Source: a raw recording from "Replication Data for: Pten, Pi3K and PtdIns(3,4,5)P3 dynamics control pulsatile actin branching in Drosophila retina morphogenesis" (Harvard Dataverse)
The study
The authors film the living Drosophila retina (pupal, inferred; exact age not recorded) by confocal microscopy, mostly one projected stack a minute for about an hour. They compare wild-type eyes with pten, Pi3K21B and Rac1 Rac2 mutant eyes, Rac1 overexpression and Pi3K-CAAX clones, using reporters of junctions, actin, myosin, signalling proteins and the lipid PIP3. Pi3K makes PIP3; Pten removes it.

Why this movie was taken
It is one of many recordings made to compare the genotypes. The eye is mutant for the Pi3K regulatory subunit Pi3K21B (deletion, EGUF method). Green is Utrophin::GFP (F-actin), magenta is Sqh::mCherry (myosin II), overlap is white. Single face-on view of ommatidia; in general each has four cone cells inside two primary pigment cells, surrounded by lattice cells and bristles. 60 frames about 60 s apart, 0 to 59 min; 0.133 µm per pixel. No stimulus is recorded. Frames are z-aligned, smoothed, z-projected and downscaled, with fixed contrast per channel, so depth is lost and brightness cannot be compared between movies. The eye is curved and the slab thin: dark edges, changing visible area or fading may be focus drift or bleaching, and sudden whole-field jumps are probably movement.

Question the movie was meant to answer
How are F-actin and myosin II distributed in retinal cells lacking Pi3K21B, and do their levels or the cell outlines change over an hour?

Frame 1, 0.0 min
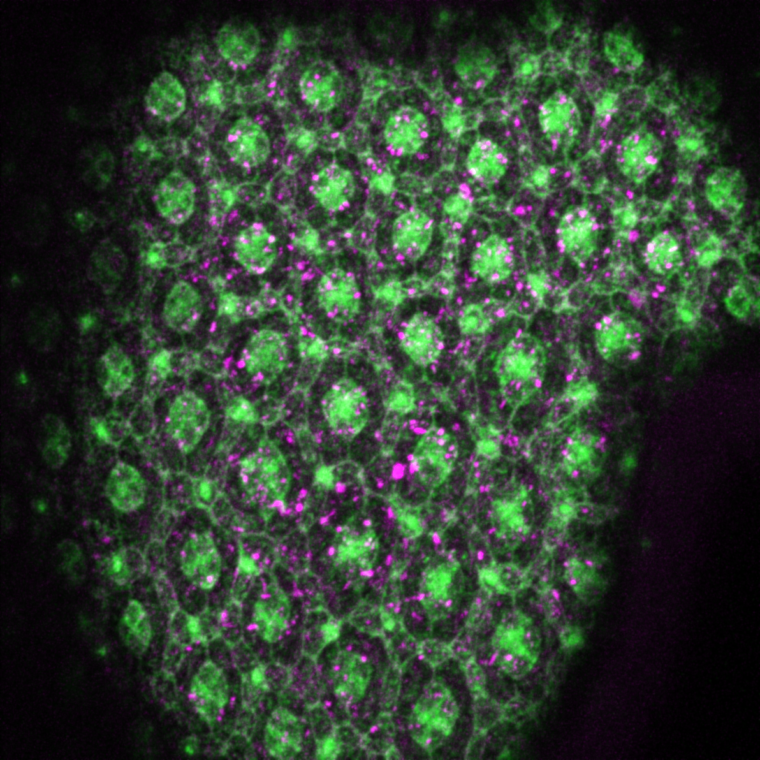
The retina is an epithelium tiled with repeating ommatidia. In each, four cone cells sit inside two primary pigment cells, while lattice cells and bristle groups fill the spaces between units. Cell outlines here normally reflect a balance: adhesion and branched F-actin tend to expand contacts, and myosin II pulling on actin shortens them. Pi3K makes PIP3, which in other cells promotes actin assembly, often through Rac. Pi3K21B is the regulatory subunit that helps bring the catalytic subunit to activated receptors, so its loss should lower PIP3, though this movie does not measure it. The hour of imaging asks how F-actin and myosin are arranged without it, and whether either fluctuates as contacts change.

The mutant eye has still built recognisable ommatidia. Utrophin::GFP is strongest across the cone-cell clusters, suggesting dense apical F-actin, and in compact foci between ommatidia that are probably bristle cells. The primary pigment cells form an actin-poor ring around each cluster. Lattice cells carry fine outlines where F-actin and Sqh overlap, consistent with junctional actomyosin. Their crowded, uneven mesh could mean an unfinished lattice, a mutant effect or overlapping depths. Sqh also forms bright puncta around cone clusters and among lattice cells; these may be myosin assemblies, or mCherry accumulating in vesicles. One frame cannot show whether any of this is pulsing.

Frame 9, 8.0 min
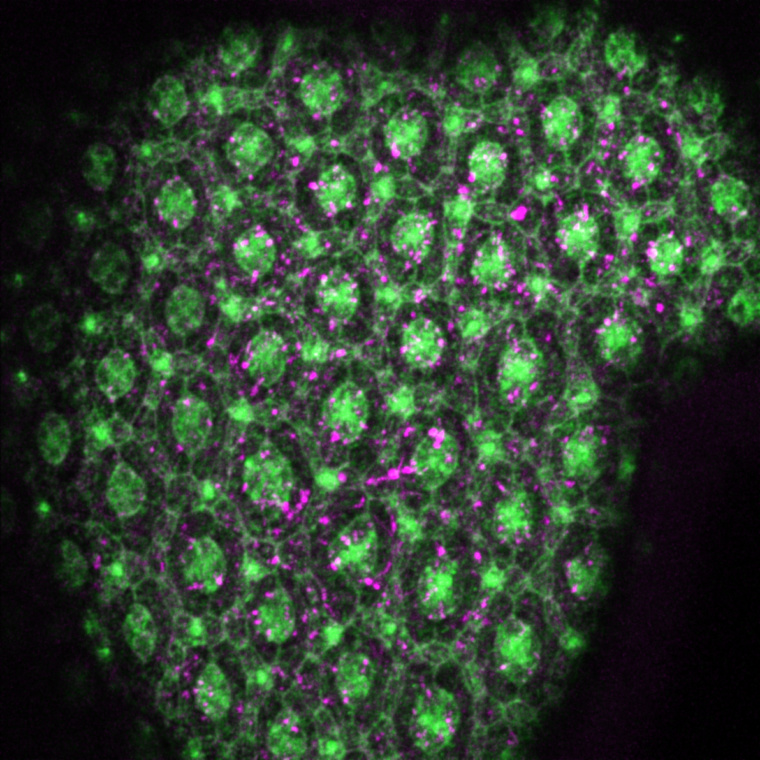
The retinal lattice holds its arrangement while bright Sqh-containing bodies move within or beneath it. Beside one cone-cell cluster, a compact Sqh aggregate breaks into several pieces that keep rearranging, and by 8 min they form a string running outward across the primary pigment cells. Farther up the eye, small neighbouring puncta among lattice cells gather into one larger body, which then persists. Most other puncta change place from minute to minute.

These bodies have no matching Utrophin::GFP, and cell outlines do not visibly shorten or bend around them. That favours mobile vesicles over contractile actomyosin, though it does not settle it. mCherry resists acid and breakdown, so it can persist in lysosomes; motor transport and fusion could probably explain the strings and the merging.

The fine junctional F-actin and Sqh show no clear, sustained change, and cone clusters and bristle foci keep their places. More ommatidia appear along one margin, probably because the curved eye shifted slightly in focus.

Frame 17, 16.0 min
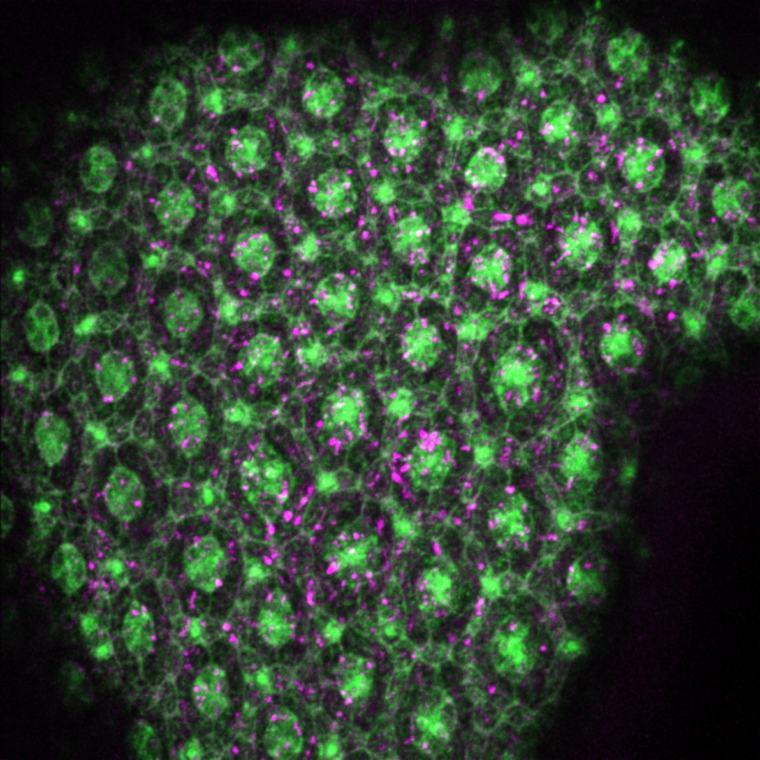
The Sqh-containing bodies keep being redistributed while the epithelium around them holds still. The string across the primary pigment cells breaks up within a few minutes. By 16 min that ommatidium instead has many separate Sqh puncta over its cone cells and along their border, though their paths cannot be traced at one frame a minute.

The large body among the lattice cells is elastic rather than fixed in form. It is drawn out to almost 4 µm at 9 min, sits as a compact mass with a separate piece at 10 min, and is compact again at 11 to 12 min. It trails small puncta at 13 min, stretches to about 4 µm by 15 min and is two similar pieces at 16 min. I suggested fusion earlier; this makes temporary clustering, or fusion followed by fission, just as likely. Pulling by microtubule motors could probably produce such stretching, but no motor or vesicle marker is imaged.

Junctional F-actin and Sqh show no sustained change, and neighbouring outlines neither shorten nor bend as the bodies split, again arguing against them driving contraction. Cone clusters near one margin gain Sqh puncta just as more ommatidia come into view there, so a focus shift is the safer reading than new myosin assembly.

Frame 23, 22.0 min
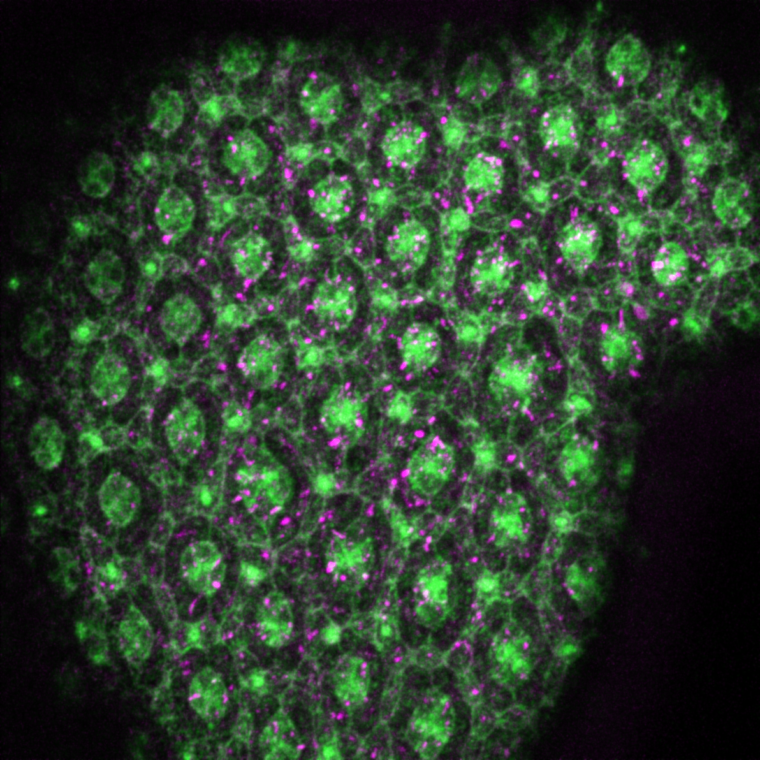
The Sqh-containing bodies continue to turn over in position while the actin architecture persists. In the ommatidium that had gathered many puncta by 16 min, they scatter around the cone cells, crowd along one side at about 19 to 20 min, then disperse again. By 22 min only a few large bodies remain at the cone-cell border. Among the lattice cells, the two pieces seen at 16 min are one elongated body at 17 min and a compact one at 18 min; it shrinks to a small remnant at 20 min and is larger again at 21 to 22 min. Gathering and scattering at the same places fits reversible clustering of transported vesicles better than growth of a stable myosin structure, although bodies leaving the thin slab could account for some losses.

The cone clusters stay recognisable through these rearrangements, and lattice junctions keep their fine F-actin and Sqh without a sustained local rise.

Ommatidia along one margin lose both markers abruptly between 17 and 18 min, by about a third, while the interior dims only a few per cent. A loss this sudden and confined to the edge of the curved eye means the imaged slab changed, not that those cells took their actin apart.

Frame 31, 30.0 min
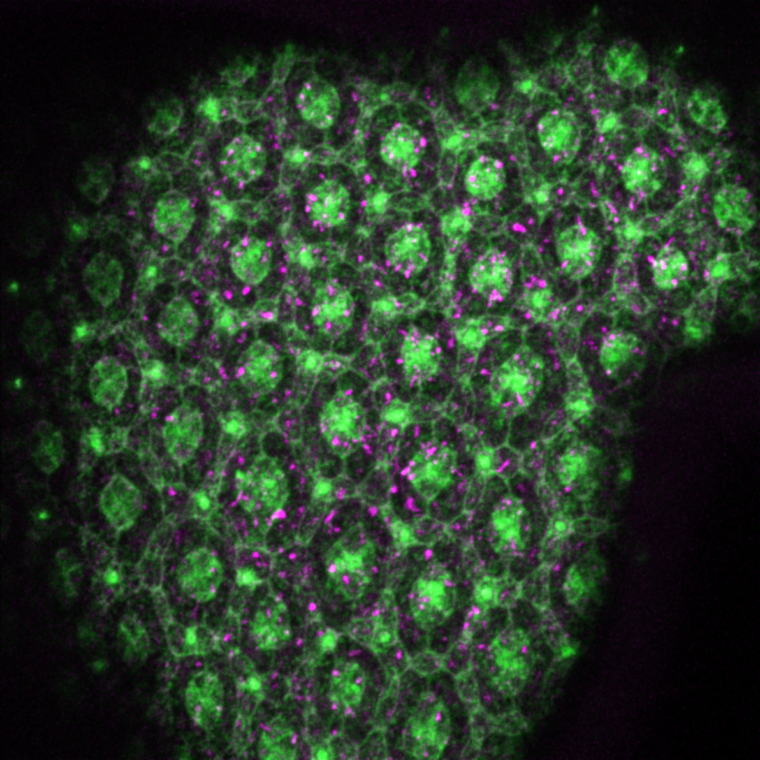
Sqh-containing bodies keep moving through largely stationary cells, and some of their paths now look directional. Beside the central ommatidium whose cone-cell border held a few large bodies at 22 min, an elongated body points outward over the primary pigment cells at 23 min. The bodies look rounder at 25 min and are streaked again at 29 min. By 30 min small ones are scattered, but large ones still sit along one side of the cone cells, where a body has been present from minute to minute. Streaks pointing away from the cone cells fit vesicles travelling along aligned tracks, probably microtubules, although movement during stack acquisition could also stretch them.

The large body among the lattice cells holds its place but not its size. It stretches to about 3 µm at 24 min, falls to less than half that area at 26 to 27 min and is larger again from 28 min. Material therefore probably joins and leaves at a fixed site, unless the body moves partly out of the slab.

Bristle foci and cone clusters keep their arrangement, and no junction visibly shortens. Ommatidia along one margin brighten slowly until 28 min and then dim together in a single minute, while interior lattice outlines hardly change. That is a second sudden change in sampled depth, not actin loss.

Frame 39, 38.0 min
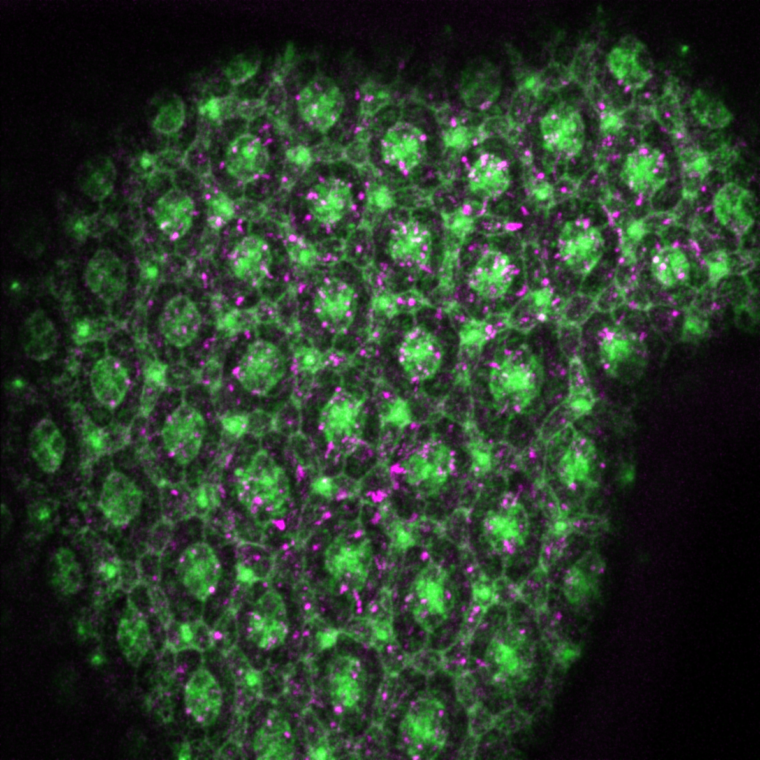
The Sqh-containing bodies go through another round of scattering and gathering while the cells keep their shapes. Beside the central ommatidium, elongated bodies converge near the primary pigment cell's outer edge at 33 min, separate into many puncta at 34 min, then regroup from 35 min. By 38 min they form two compact clumps, one at the side of the cone cells where large bodies sat at 30 min and one farther out. Returning to the same border suggests a preferred collecting site, perhaps where microtubule tracks meet, rather than random drift.

The large body among lattice cells is lost after 30 min: only small pieces occupy its neighbourhood from 31 to 35 min, apart from a moderate body at 33 min. A round body is back in the same place at 36 min, larger and stretched by 37 to 38 min. Repeated assembly at one place fits this better than a single tethered body, although drifting out of and back into the slab would look similar.

Neither site shows a matching F-actin rise or junction shortening, so contraction still looks unlikely. Marginal ommatidia that had faded become visible again together, supporting a focus shift over actin loss.

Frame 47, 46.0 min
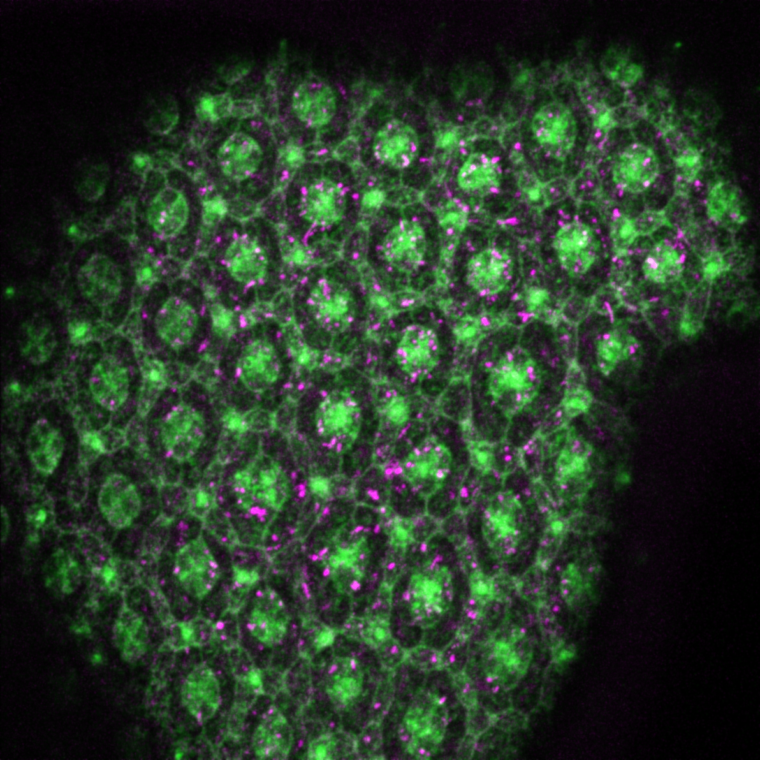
The Sqh-containing bodies keep redistributing through a nearly stationary epithelium, and the behaviour is clearly not confined to the central ommatidium. Short streaks appear and disappear beside several cone clusters from one minute to the next: one points outward from a marginal cluster at 41 min and again at 46 min, and a curved one lies at a primary pigment border at 42 min. That suggests a general transport process in these cells, probably along microtubules, though motion during a stack could exaggerate the streaks.

Beside the central ommatidium, the two clumps spread into strings and puncta by 39 to 41 min, then clumps are present near the same region again at 46 min, supporting a preferred collecting site. The large body among lattice cells is round at 39 min, carries a tail from 40 to 44 min, and has about half its area by 45 to 46 min, having shed material or partly left the slab.

Cone clusters and lattice junctions show no matching shortening, and lattice outlines are no sharper than before. One margin of the eye loses its ommatidia steadily while another holds, as if the curved surface were tilting through the slab, so the fading says nothing about actin in those cells.

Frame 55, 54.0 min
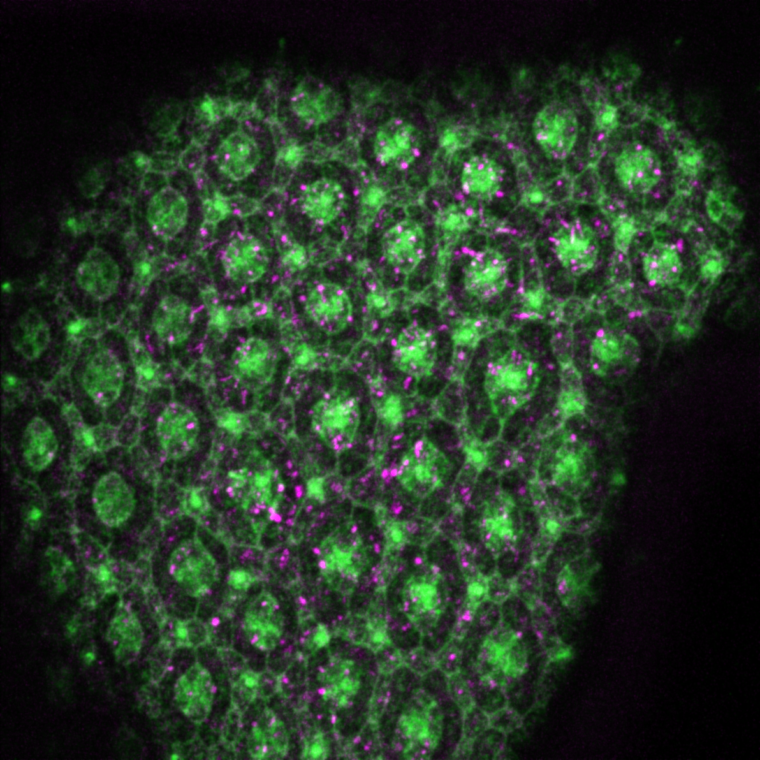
The Sqh-containing bodies run through another cycle of dispersal and regrouping while the epithelium stays put. Beside the central ommatidium, the clumps line up into a string by 49 min, become several elongated bodies at 50 to 51 min, thin out at 53 min and gather again at the cone-cell border by 54 min. A neighbouring ommatidium's clump also spreads and regroups along its cone-cell edge. Recurrent return to these borders strengthens the case for preferred collecting sites. By contrast, a body beside a bristle focus between these ommatidia is present in every view, so some may be confined locally. The lattice-cell body is missing at 47 to 49 min and only small or thin pieces occupy its place after that.

Near the far margin, streaks stand out from one cone cluster from 52 min, and several radiate from it at 54 min, again suggesting transport along aligned tracks, probably microtubules.

No junction visibly shortens as bodies gather. At one cone cluster an F-actin line runs from its pole to the edge of the primary pigment cells throughout and looks strongest at 54 min. Its position fits the seam where the two primary pigment cells meet, and since marginal ommatidia fade over the same interval, changing depth could explain its contrast.

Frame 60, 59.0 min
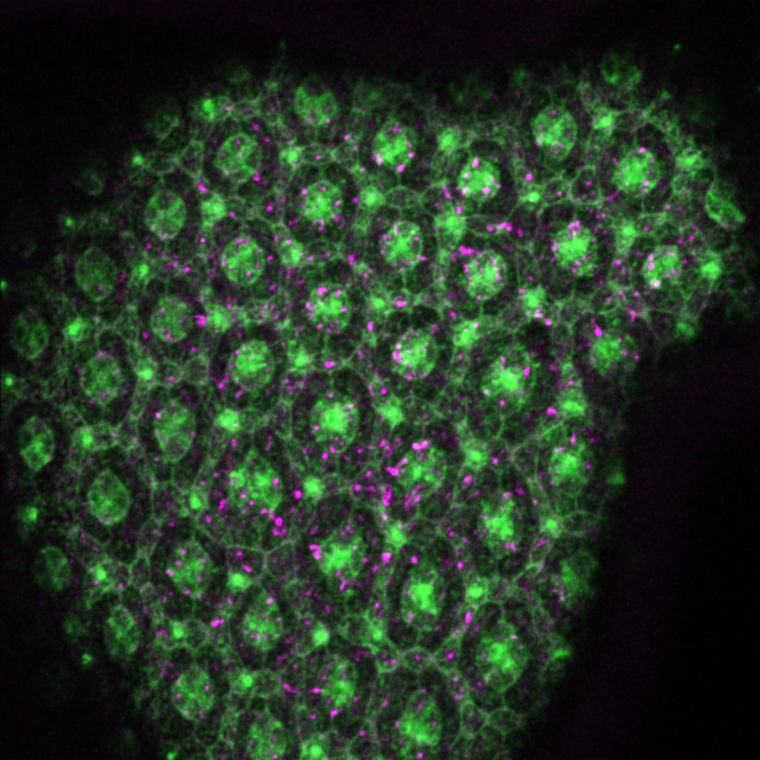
The Sqh-containing bodies finish the hour still exchanging places through a stable epithelium. The central ommatidium's bodies pack into a compact clump just outside the cone cells at 56 min, break into elongated pieces at 57 to 58 min, and by 59 min are split between the cone-cell border and the surrounding cells. A neighbouring ommatidium gains a group along one cone-cell edge from 57 min, and a large lattice-cell body is back at its old site by 58 min. At the far cluster one or two streaks remain at 55 to 56 min; only a short one is left at 57 min, a long one stands out at 58 min and none at 59 min. Over the hour, elongated bodies beside cone clusters pointed outward more often than chance would give (about half within 30° of the outward direction, against a third), which fits intermittent transport on aligned tracks, probably microtubules, better than lasting actomyosin cables.

The seam between the two primary pigment cells stays visible to 57 min and then weakens, so a change in sampled depth remains the likely cause.

Across the hour, interior junctional F-actin falls by about 15% and Sqh by about 24%, gradually and with similar losses between junctions. Bleaching or depth therefore explains this better than selective loss from junctions. Only comparison with wild type can show whether Pi3K21B loss affects either the junctions or the mobile bodies.

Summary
The retina packs cone-cell clusters, primary pigment cells, lattice cells and bristle groups into a stable epithelium. Junctional F-actin and myosin normally help set its contact lengths. Throughout 0 to 59 min, Utrophin::GFP marks dense F-actin over cone clusters and in probable bristle foci. The primary pigment cells stay comparatively actin-poor, and fine lattice outlines carry both F-actin and Sqh. The cells keep their arrangement, and no sustained junction shortening is visible.

The conspicuous activity is in bright Sqh bodies without matching F-actin. Beside a central ommatidium they form a string at 8 min, scatter over and around the cone cells by 16 min, point outward at 23 min, clump at 38 and 46 min, and disperse again by 59 min. A large body among lattice cells splits at 16 min, shrinks at 20 min, is reduced to small pieces from 31 to 35 min and returns to the same place. Vesicle transport, probably along microtubules, explains this better than contraction, but neither was tested. Sampled depth changes too: one margin brightens slowly but dims abruptly at 18 and 29 min, while another fades through the hour.

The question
The movie answers this partly. Distribution is clear in the 0, 16, 30, 46 and 59 min frames: F-actin is strongest over cone clusters and probable bristle foci, weak across primary pigment cells, and fine along lattice junctions, where it overlaps Sqh. Much of the brightest Sqh is in mobile bodies instead. Outlines persist. Interior junctional F-actin declines by about 15% and Sqh by about 24%, with nearly proportional losses off the junctions (11% and 20%), so bleaching or depth is the likelier cause and no selective junctional change is shown. Small lattice patches also vary in F-actin by about 10%, persisting 1 to 2 min, much as in two wild-type Utrophin movies; movement and focus contribute, and display settings differ, so this is only a rough match. No wild-type Sqh movie was available, so no Sqh feature can be attributed to Pi3K21B loss.

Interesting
1. Bright Sqh bodies move, gather and split without matching F-actin. They could be lysosomes retaining mCherry, whose fluorescence persists there in other cells (PMC3931630), or non-junctional myosin assemblies. I favour vesicles with moderate confidence. Lysosome or endosome markers, Sqh carrying a different tag and mCherry alone would distinguish these.

2. Bodies repeatedly regroup beside the same cone-cell borders (38, 46, 54 and 56 min), and elongated ones there tend to point outward (about half within 30° of radial, against a third by chance). Cells may have collecting sites joined by microtubule tracks. Recurrence is fairly certain, but the mechanism is not. Faster volumetric imaging with a microtubule marker, then microtubule depolymerisation or dynein inhibition, would test it.

3. Large bodies are concentrated around a few ommatidia from 0 to 59 min, chiefly one central unit, while many others carry mainly small puncta. This could reflect local differences in cell clearance or stress, or unequal depth on the curved eye. Confidence in a biological difference is low. Deeper stacks across several mutant and wild-type eyes, with lysosome and cell-death markers, would separate these.

4. F-actin over cone clusters becomes slightly more central in 25 of 28 interior clusters, the centre-to-edge ratio rising from about 1.42 to 1.55 over the hour. Cone-cell actin may be reorganising, or the slab may be moving deeper, toward photoreceptor membranes. Depth is the simpler reading; resolved stacks with a junction marker would tell.

